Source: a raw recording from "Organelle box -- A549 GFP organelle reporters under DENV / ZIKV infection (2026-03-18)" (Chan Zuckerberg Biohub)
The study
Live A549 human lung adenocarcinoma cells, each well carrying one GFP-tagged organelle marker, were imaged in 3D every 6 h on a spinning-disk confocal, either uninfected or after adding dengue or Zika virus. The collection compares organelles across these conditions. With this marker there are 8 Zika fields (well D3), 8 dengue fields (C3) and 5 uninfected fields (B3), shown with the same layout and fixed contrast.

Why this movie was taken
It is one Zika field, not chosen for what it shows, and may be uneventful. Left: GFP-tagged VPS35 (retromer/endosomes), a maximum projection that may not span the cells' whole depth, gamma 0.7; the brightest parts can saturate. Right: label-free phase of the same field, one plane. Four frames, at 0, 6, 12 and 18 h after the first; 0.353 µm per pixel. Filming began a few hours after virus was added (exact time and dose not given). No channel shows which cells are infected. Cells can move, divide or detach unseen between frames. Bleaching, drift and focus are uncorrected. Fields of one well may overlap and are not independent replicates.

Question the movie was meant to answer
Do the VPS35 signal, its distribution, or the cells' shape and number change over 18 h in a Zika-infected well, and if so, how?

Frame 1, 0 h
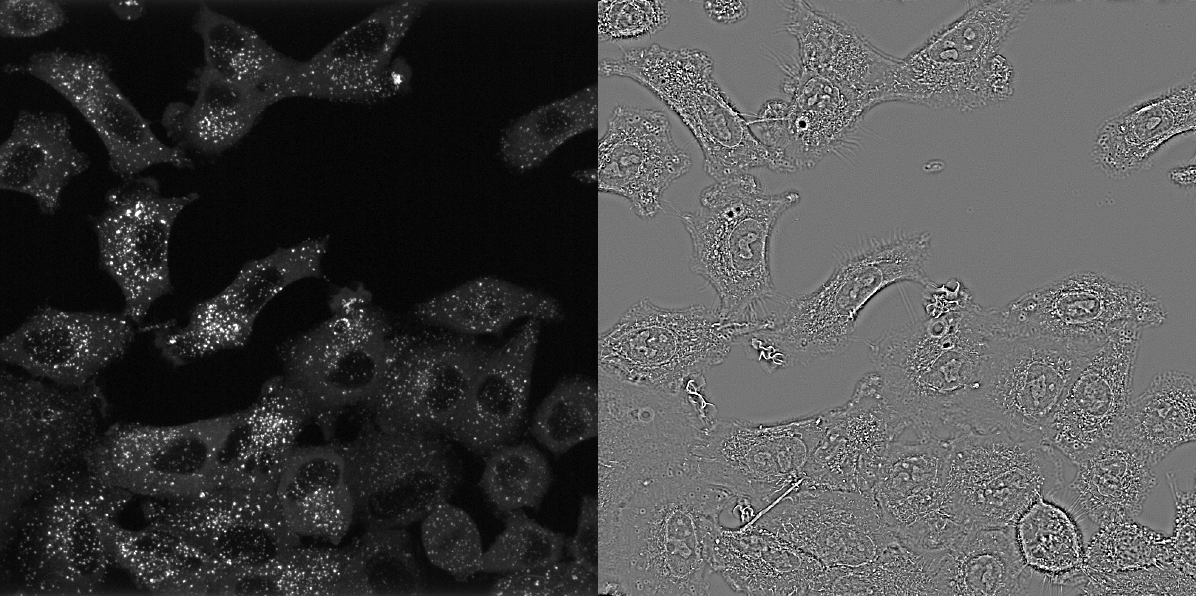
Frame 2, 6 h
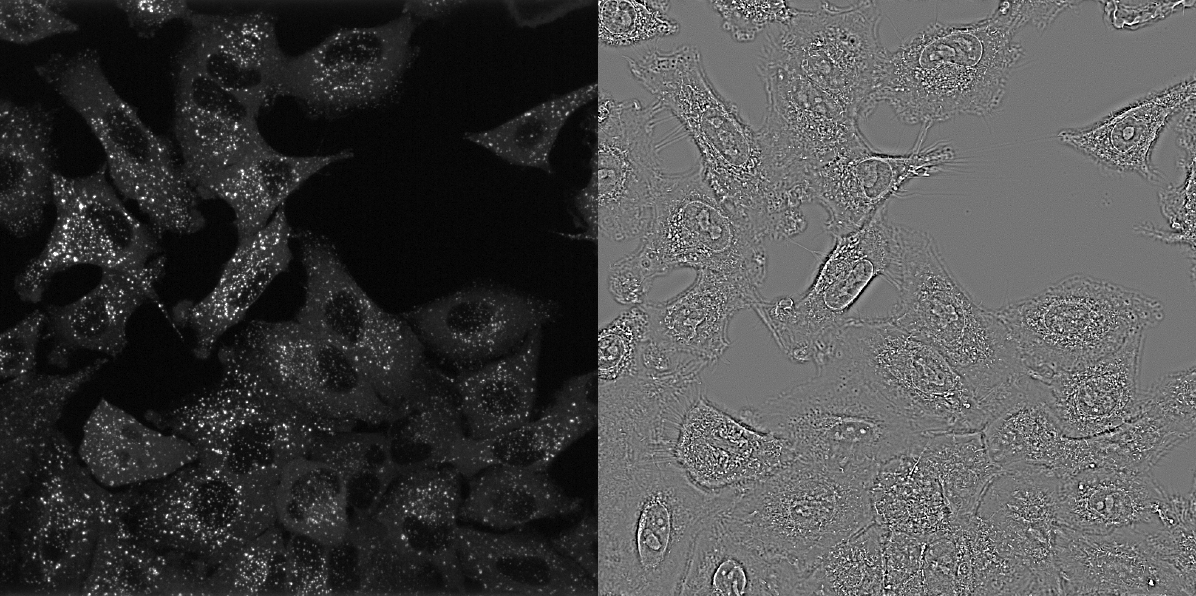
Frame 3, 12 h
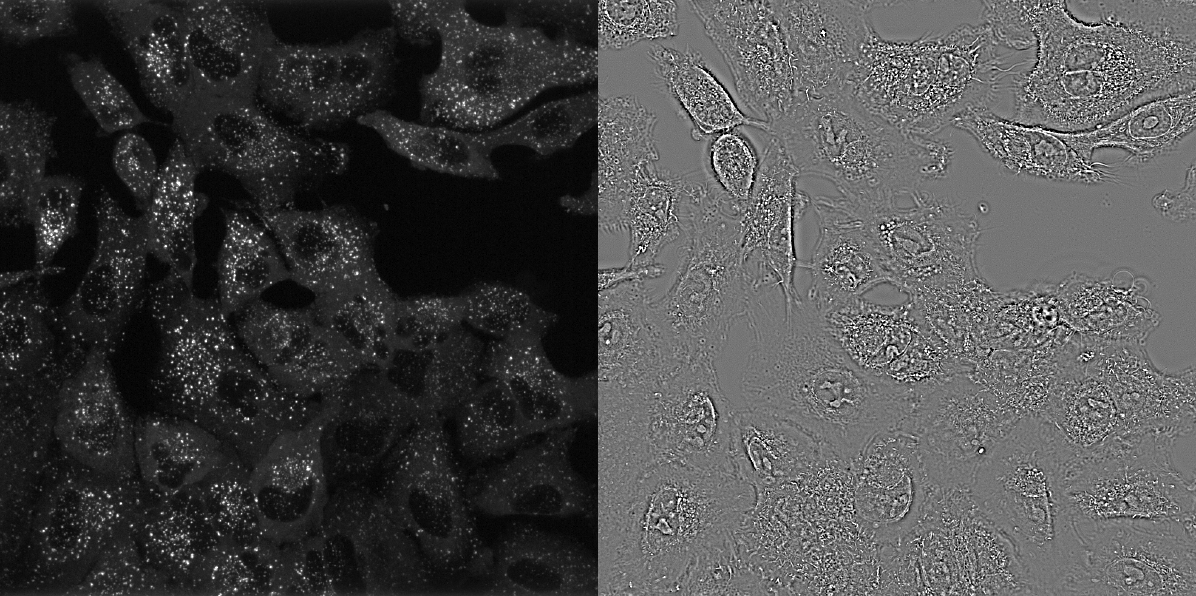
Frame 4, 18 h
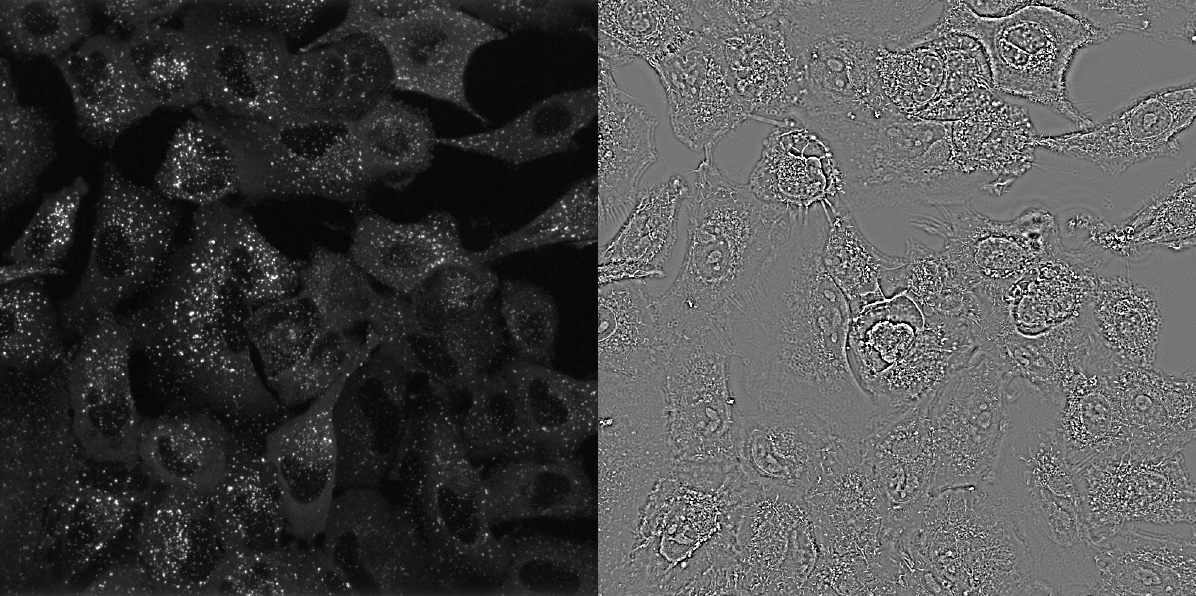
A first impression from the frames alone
Several cells acquire sharp, irregular contours around the nuclear region by 18 h. At 18 h phase shows abrupt, winding or scalloped boundaries around the nuclear region of a few cells, far more than at 12 h. The notes record a similar rise in two other Zika fields and none in three uninfected fields, so simple crowding is a weaker explanation. At least one affected cell keeps ordinary VPS35 puncta, so the contours do not require retromer rearrangement. Early virus-induced rounding, vacuolation along remodelled ER, membrane folding, overlap or engulfment are all possible. Infection was not marked, and the fields of one well are not independent.

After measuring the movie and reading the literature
Clear, sharp-edged pockets in Zika-well cells by 18 h
At the last time point, all three fields examined from one Zika well, but neither uninfected field, show a few cells or cell clusters with clear, sharp-outlined pockets; virus-induced vacuoles are the leading guess, but gaps between overlapping cells remain nearly as plausible.

Whether these cells are infected, whether the pockets are inside one cell, and whether the effect repeats in another well could not be tested. What follows is a description of one well per condition.

Seen: at 18 h the Zika field contains sharp, winding outlines that were weak or absent at 12 h. Of the four places named, two enclose a smooth clear pocket; one is an outline around a nucleus and one is a set of arcs and rims. The first reader therefore grouped unlike things. Only the mid-sheet and lower-left cells can be compared with 12 h at all.

In shuffled tiles, scored by a viewer who had already seen the frames, clear pockets were in 7 of 27 Zika tiles at 18 h, 0 of 27 at 12 h, 0 of 18 uninfected and 0 of 9 dengue tiles at 18 h. One uninfected and one dengue tile at 12 h also scored, apparently gaps. All three Zika fields examined contributed, but they are one well. Winding lines in general were less distinctive: 13 of 27 Zika against 4 of 18 uninfected tiles.

A line filter that recovers visible examples rose 2.5-, 2.1- and 4.3-fold from 12 to 18 h in Zika fields and 1.0- and 1.5-fold in uninfected ones. Against a Zika-specific reading, it rose 1.9-fold in dengue, ZIKV_6 ended below dengue and close to one control, and some 0 h values were higher still. It also picks up granules and borders.

Seven of eight hand-picked pocket points were GFP-poor relative to their surround; one was not. Nuclei are also dark, and maximum projection adds GFP from above and below, so it can hide how empty a pocket is and cannot tell vacuole from cleft. The phase image is one plane of a reconstruction: overlap of cells, or a change of plane, could draw such outlines. Texture was steady, which excludes gross blur only.

I favour early Zika-associated vacuolation at about 40%, by inference. It fits known ER-derived vacuolation, vacuolated myoblasts and A549 shape change from about 24 h after infection. Clefts or lumens among overlapping cells are close behind at about 32%, strongest in dense ZIKV_8; crowding explains ZIKV_4 and ZIKV_6 less well, since they are no fuller than controls. Engulfment is about 12%.

The record reports none of this and has no paper. The nearest paper opened is the review PMC6971992; the primary report it cites was not opened. What would be left as new is a possible, untested example in this cell line and imaging mode. The archive's 3D phase stacks could show whether pockets are intracellular; infection staining in replicate wells would test the cause.

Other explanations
1) Clefts or lumens between piled-up, overlapping or partly detached cells (about 32%). For: angular pockets in ZIKV_8 appear to lie between cells, and ZIKV_8 is the densest field (interior fraction 0.85) with the most positive tiles (3/9); B and the ZIKV_6 left cluster may be overlapping cells. Against: ZIKV_4 and ZIKV_6 (0.67, 0.68) are no fuller at 18 h than the uninfected fields (0.72, 0.73).
2) Cell-in-cell or engulfment (about 12%). For: B and the ZIKV_6 crescent look like a body in a larger space. Against: no inner nucleus resolved, no entry seen.
3) Plane of focus, phase-reconstruction edge effects, ordinary borders and nuclear rims (about 10% for the pockets; likely for C and D). For: one plane; D surrounds a nucleus; uninfected_4 has Y-shaped lines between nuclei. Against: texture ratio steady.
4) Well difference, stress from culture or filming, unrelated to virus (about 6%); not separable with one well per condition.

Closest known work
Nearest opened: PMC6971992 (passages), a review stating that Zika infection produces extensive ER-derived cytoplasmic vacuoles and paraptosis-like death, seen by time-lapse and electron microscopy. Same: clear compartments appear in an infected culture. Differs: ER origin and infection were established there, not here; no A549 statement in the passages read. Left as new: at most an untested example in label-free phase of VPS35-GFP A549.
PMC5470047 (Monel 2017), NOT opened: the primary report, known here only from citations in checks.
PMC7508361 (passages): Zika-infected human myoblasts, strong vacuolation and nuclear alterations at 48 h by electron microscopy; other cell type, later time.
PMC9431523 (passages): Zika-infected A549; impedance declines from about 24 h with rounding, detachment by about 60 h; same virus and cell, no pockets described in the passages read.
PMC13288479 (passages): replication vesicles cluster on one side of the nucleus in Zika-infected A549; a different perinuclear change.
PMC9555206 (abstract only): heparin blocks Zika-induced vacuoles in neural progenitors.

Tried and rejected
Hessian ridge detector missed the obvious cells A, B and D; discarded. Automatic pocket detector returned zero in every field, obvious pockets included; not evidence of absence. Whole-frame phase bright fraction rises 12->18 h in every field for which it was computed, so it is not specific. Folders apparently holding two further fields were visible on disk; view_frames refused them, and I did not read or use their images. The first reader's 'none in three uninfected fields' could be checked in two: it holds for clear pockets at 18 h (0/18 tiles), not for winding lines (4/18). My tile scoring was done by one viewer who already knew several of the images.

